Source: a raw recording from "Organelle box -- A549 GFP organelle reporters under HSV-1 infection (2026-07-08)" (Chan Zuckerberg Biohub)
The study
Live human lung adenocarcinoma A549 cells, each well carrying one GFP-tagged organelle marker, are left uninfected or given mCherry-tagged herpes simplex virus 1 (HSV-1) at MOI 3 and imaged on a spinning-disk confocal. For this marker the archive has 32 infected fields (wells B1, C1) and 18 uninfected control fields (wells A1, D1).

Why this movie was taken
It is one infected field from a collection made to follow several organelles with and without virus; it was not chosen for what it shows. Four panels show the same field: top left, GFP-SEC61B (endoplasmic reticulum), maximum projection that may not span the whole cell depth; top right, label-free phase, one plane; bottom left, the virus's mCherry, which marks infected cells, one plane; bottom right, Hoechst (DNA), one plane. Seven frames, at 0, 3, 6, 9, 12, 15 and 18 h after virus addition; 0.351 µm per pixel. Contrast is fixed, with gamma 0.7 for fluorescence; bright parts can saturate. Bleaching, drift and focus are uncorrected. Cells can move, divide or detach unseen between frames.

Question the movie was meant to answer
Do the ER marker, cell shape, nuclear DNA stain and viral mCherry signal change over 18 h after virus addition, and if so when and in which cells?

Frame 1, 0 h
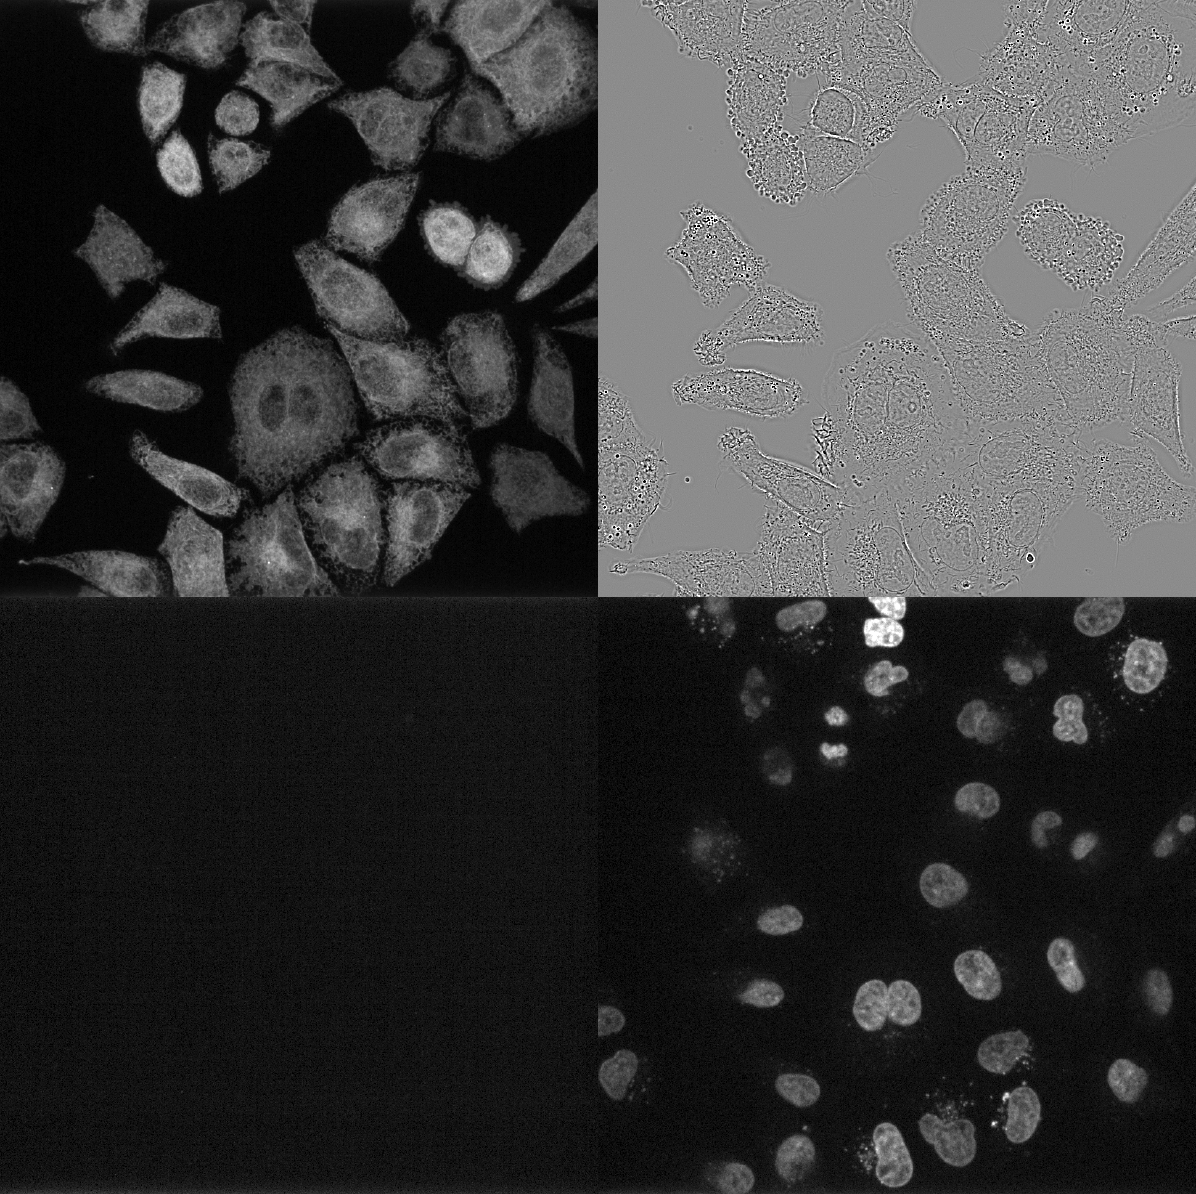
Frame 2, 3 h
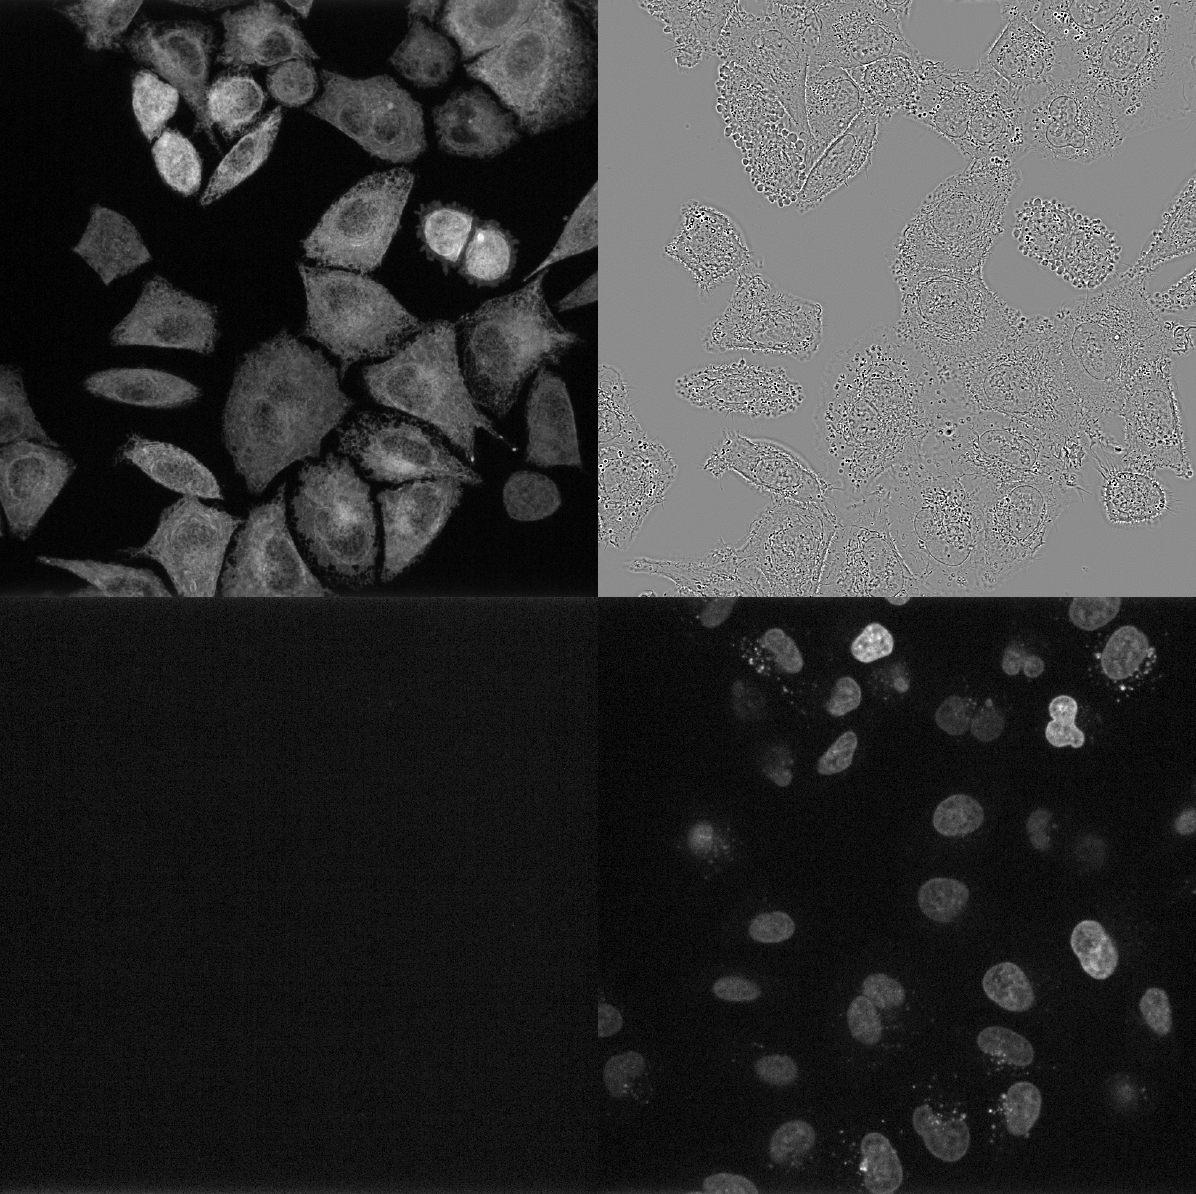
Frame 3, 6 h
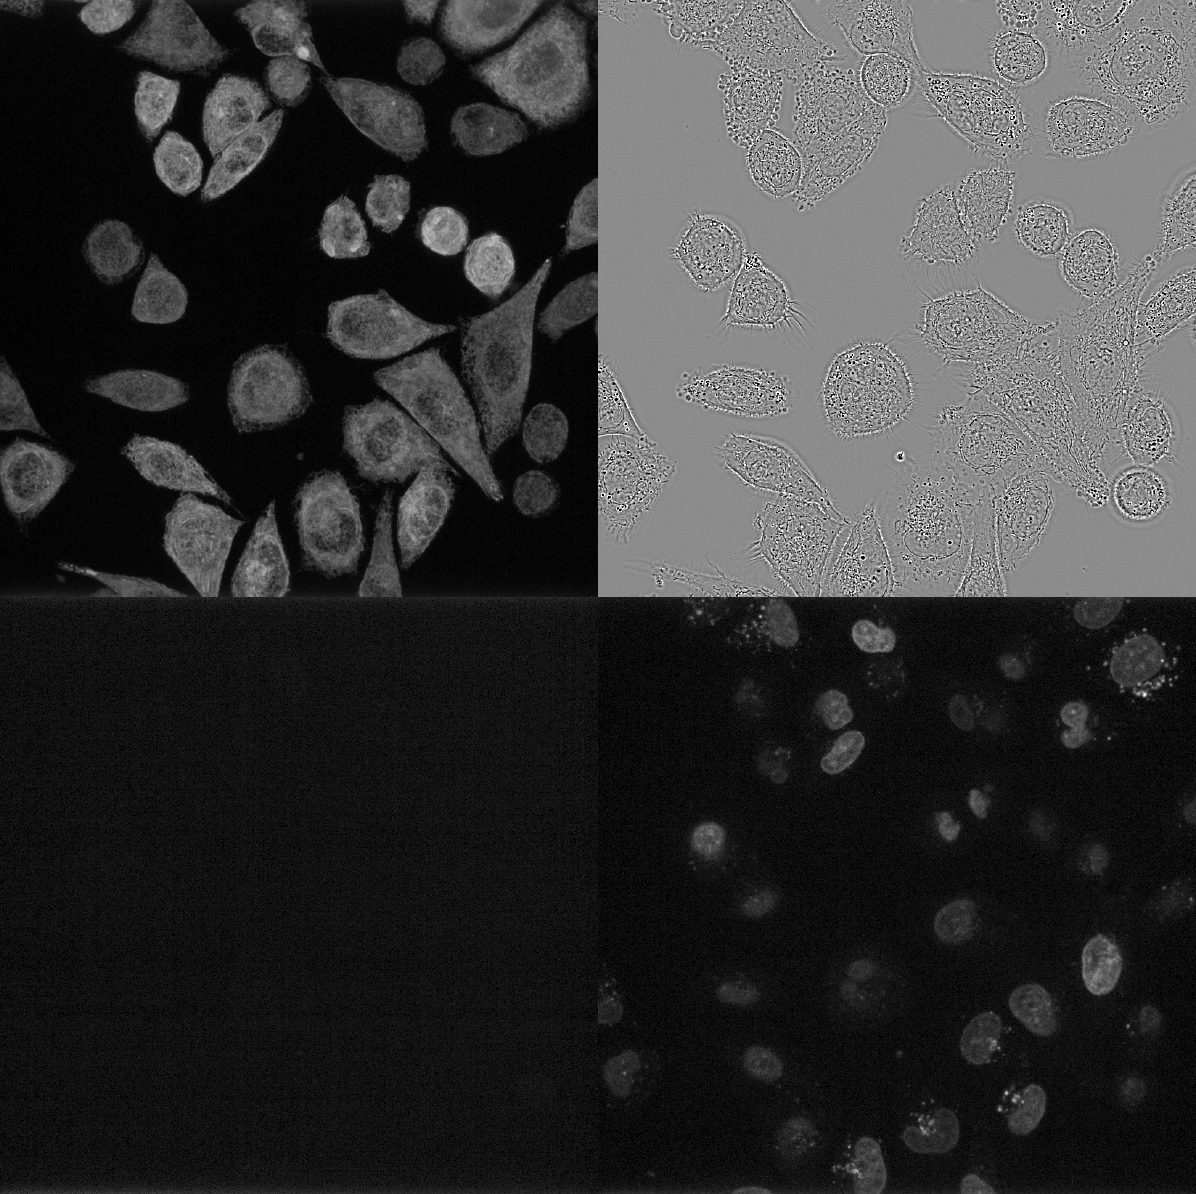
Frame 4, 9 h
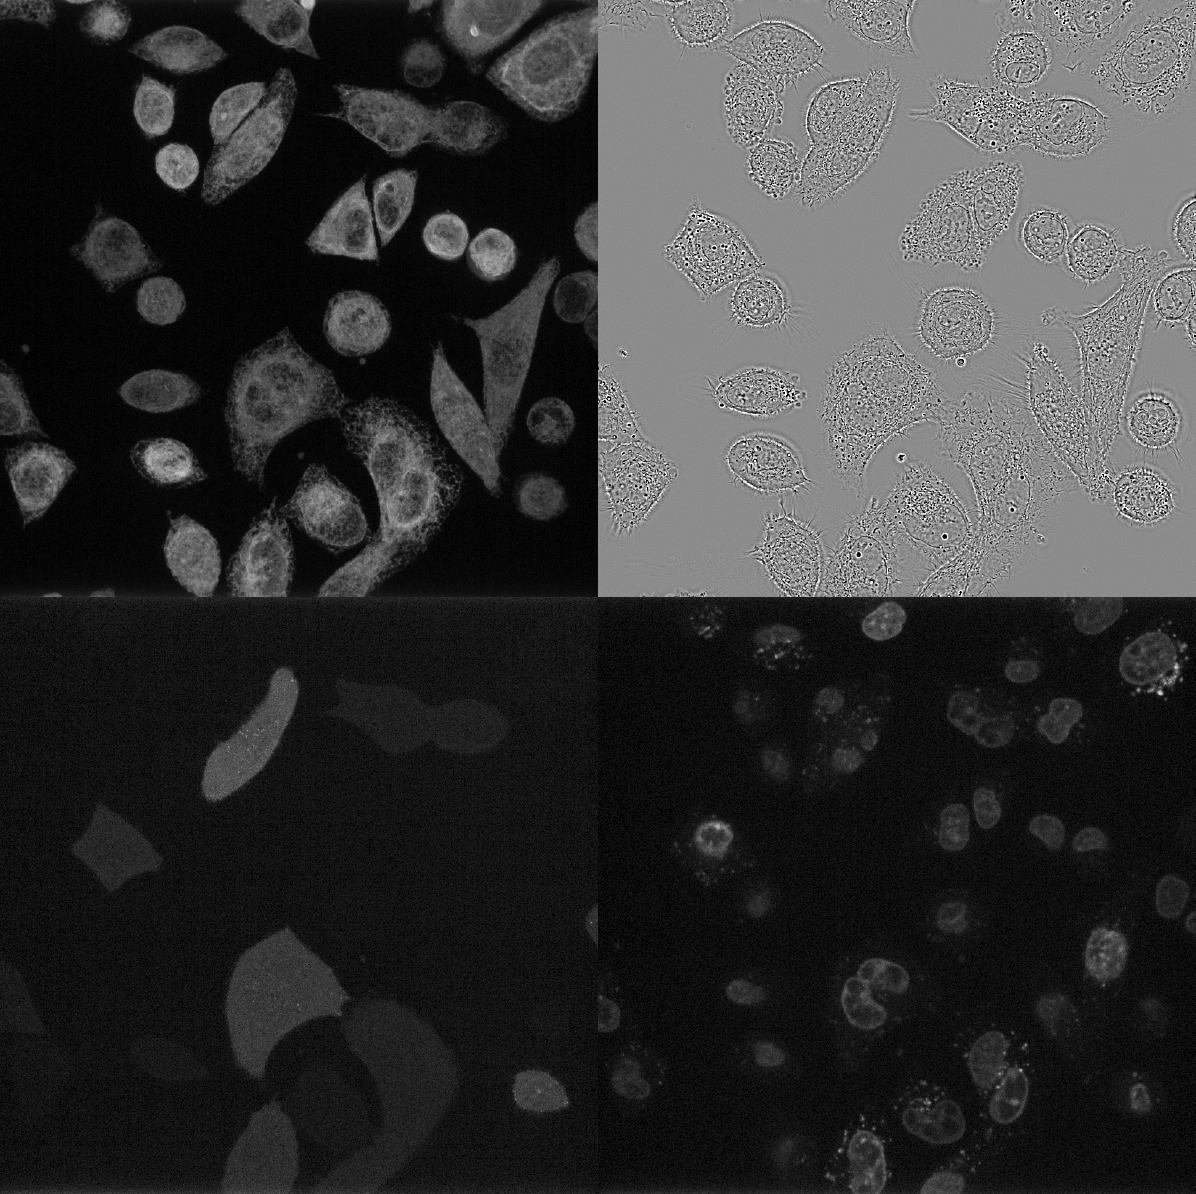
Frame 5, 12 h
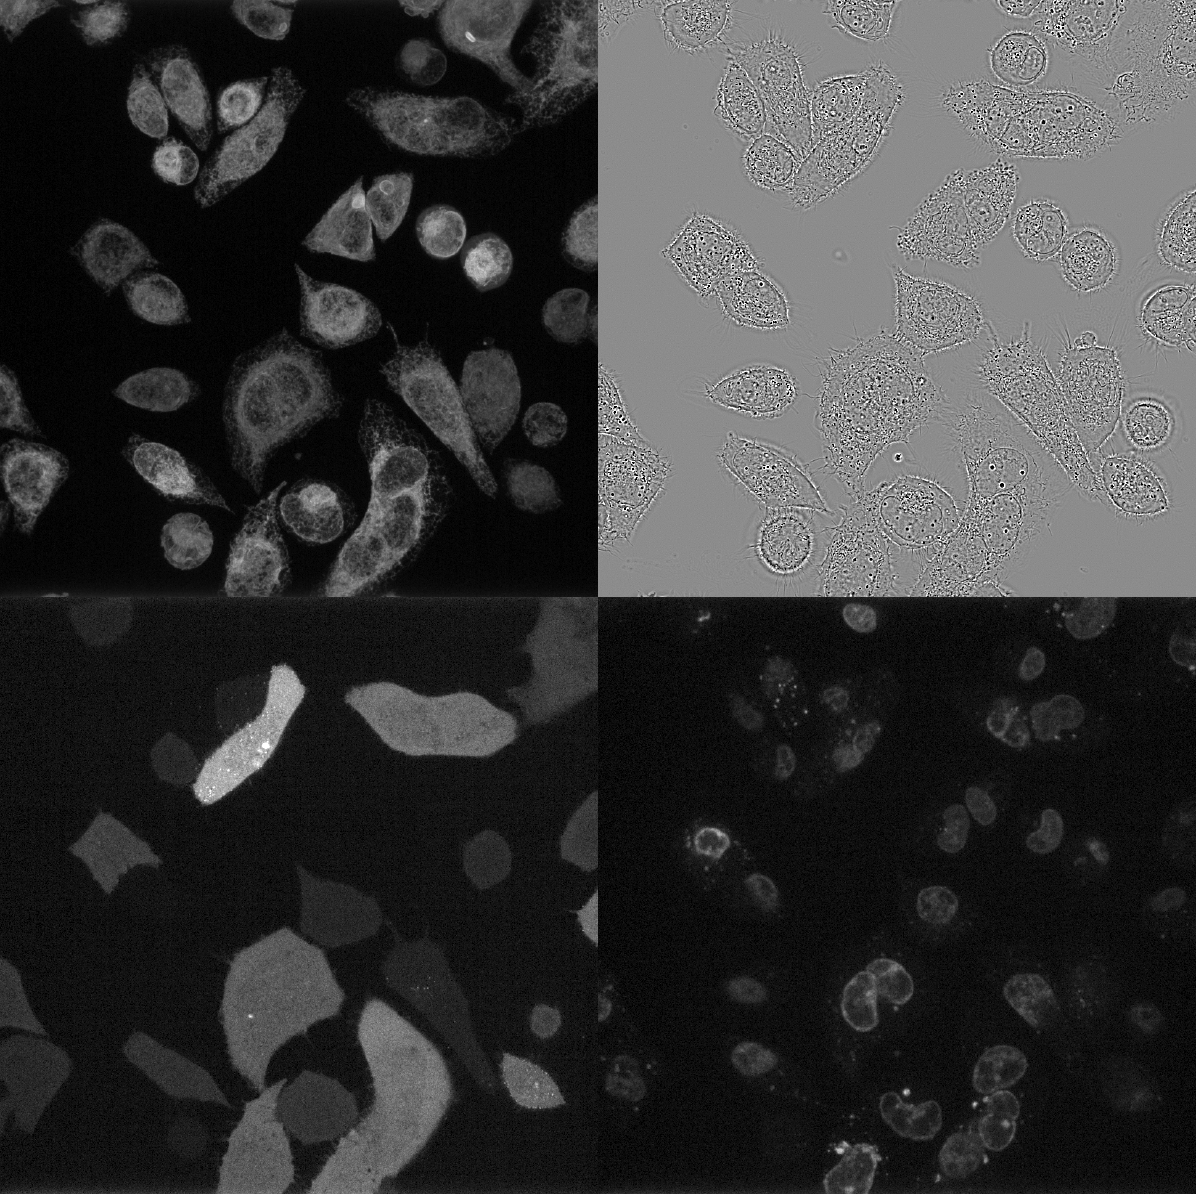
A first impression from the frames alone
Near-synchronous contraction precedes a strongly staggered viral reporter. Seen: many cells pull in between 3 and 6 h, and ER-marked area falls from about 49% to 40% of the field (earlier notes). At that point mCherry is only a trace in two cells. Clear mCherry is then spread over 9-18 h, so the shape response looks more synchronous than expression. Known: incoming HSV-1 particles and tegument proteins can act on cells before new viral genes are expressed, and immediate-early genes start early. Inference: contraction may report something most cells receive together, such as virion contact, tegument, immediate-early products or a soluble signal. The delay in mCherry would then come from later steps. Two other infected fields fell and three uninfected fields rose over the same interval, but that does not separate virus from other inoculum components.

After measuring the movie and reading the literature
Most infected cells shrink before they glow
In three filmed fields of lung cells given herpes virus, 38 of the 44 tracked cells that came to show the viral red signal had already lost 30 % of their area, and cells that shrank earlier tended to light up earlier, but the delay varied widely.

What could not be tested comes first. There is no film of mock inoculum, inactivated virus or blocked viral gene expression, and frames are 3 h apart. The cause of the contraction is therefore untested.

The first reader saw many cells pull in between 3 and 6 h while viral mCherry lit up cell by cell later, and proposed that contraction reports something most cells receive together.

The contraction is real. ER-marked area falls from 50.7 to 40.8 % of the field, phase images show rounded cells with retraction fibres, and phase area falls too. Two infected fields from another well do the same; three uninfected fields spread.

The order holds for most cells. I linked 50 cells by hand in three infected fields and measured area and mCherry. Of 44 that lit by 18 h, 38 had already lost 30 % of their area, one lit first, and five never lost that much. Five others contracted and never lit. In the 39 with both events, median contraction was 5.1 h and onset 9.0 h.

Synchrony is weaker than claimed. Thirty-five of 44 contractions fall within 3-9 h, but they run from 1.6 to 13.7 h, with SD 2.6 h against 3.2 h for onset. Early contractors tend to light early: rho 0.68 pooled, 0.46 to 0.83 by field, 0.58 stratified (p=0.0005). That was the reader's own criterion for refutation.

My alternative, that contraction belongs to each cell's own infection course, has limits. The lag (SD 2.6 h) varies as much as contraction itself, so no fixed delay is shown. With a 60 % area cut, order holds in only 79-90 % and contraction is no tighter than onset. A shared stress plus a per-cell effect remains a serious rival.

Projection or optics alone are unlikely: phase agrees at field level, one rounded cell brightens 20-fold with little area change, and the binucleate cell brightens while spreading from 730 to 1296 µm². But per-cell area was not repeated in phase, single-plane mCherry may under-read flat cells, and my links were not blinded. Cells were selected for being separable, and only four control cells were usable.

The record has no paper. The nearest known work is live imaging of virus-induced contraction (PMC6249643); staggered HSV-1 reporter onset (PMC5671993) and smaller, rounder HeLa cells at high expression (PMC10374626) are also known. What may be new is only the within-cell order and partial correlation, in three fields of one experiment.

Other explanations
1) Mixture: a shared stress or signal acting over about 3-9 h plus a per-cell infection effect. For: 35 of 44 crossings in 3-9 h, variable lag, contracted cells that light late or never. Against: nothing decisive; mock and inactivated virus were not filmed. About 0.3. 
2) One synchronous trigger alone (contact, soluble factor, inoculum). For: 20 of 44 crossings in one 3-h bin. Against: crossing times rank with onset in 3 of 3 fields, the first reader's own refutation. About 0.08. 
3) Host state setting both clocks. Starting area predicts neither (rho 0.11 and 0.14, both p>0.4); cell cycle, density and adhesion untested. About 0.05. 
4) Measurement. The GFP projection may miss part of a cell's depth and GFP dims (summed signal falls about 19 % from 3 to 6 h), which could shrink masks; but phase and all six thresholds agree at field level. Per-cell area was not repeated in phase. mCherry is one plane, so a flat cell may look dimmer until it rounds, which could feed both the order and the correlation; against it, A brightens 20-fold over 6-9 h with little area change (223 to 256 µm²), and C brightens while spreading. As whole cause about 0.02. 
5) Mitosis: one cell that appeared to divide was left out; cannot explain sustained loss.

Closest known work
NEAREST: PMC6249643 (opened by passages), live holo-tomography. HSV-1-GFP-infected HeLa at MOI 10 show cytopathic effect from 8-10 h; vaccinia-infected cells shrink and recover cyclically. Same: virus-induced contraction in live cells. Differs: in the passages read, no per-cell HSV-1 contraction against reporter onset. 
PMC5671993 (opened by passages): mCherry HSV-1, MOI 5, Vero; most onsets at 100-300 min, varying by over 3 h. Same: staggered onset. Differs: no shape measure in the passages read. 
PMC10374626 (opened by passages): fixed HeLa and A549; one HeLa subpopulation with higher viral expression is smaller and rounder, while cell size does not correlate with viral gene expression. Differs: snapshots, no order within a cell. 
PMC5676043 (opened by passages): live tracking; cell cycle, motility and density help predict whether expression starts. Differs: not contraction before onset. 
PMC2882321 (opened; search terms found no match): title says ICP0 dismantles microtubules. 
LEFT AS NEW: only the order and rank correlation of contraction and reporter onset in the same cells, not found in nine searches' worth of titles at most and few papers opened.

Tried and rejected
First watershed lost dim touching cells; replaced by larger seeds on a gradient landscape, remaining bad frames set aside by hand. Main-movie cell C's 0 h area was taken from the first segmentation (2066 µm²). Fused cells, the cell that appeared to divide, several dim or border cells and one lost after 6 h were left out, so the 50 are not all cells and the choice may bias the result. Late control areas at low fixed thresholds reach almost 100 % and were not used. Not done: blinded re-linking, per-cell area in phase, more control cells, the same-well field B_1_13, the remaining fields. Folders other3 and other7 were in the data directory although I had not opened them; the five-movie limit was reached and they were not analysed.

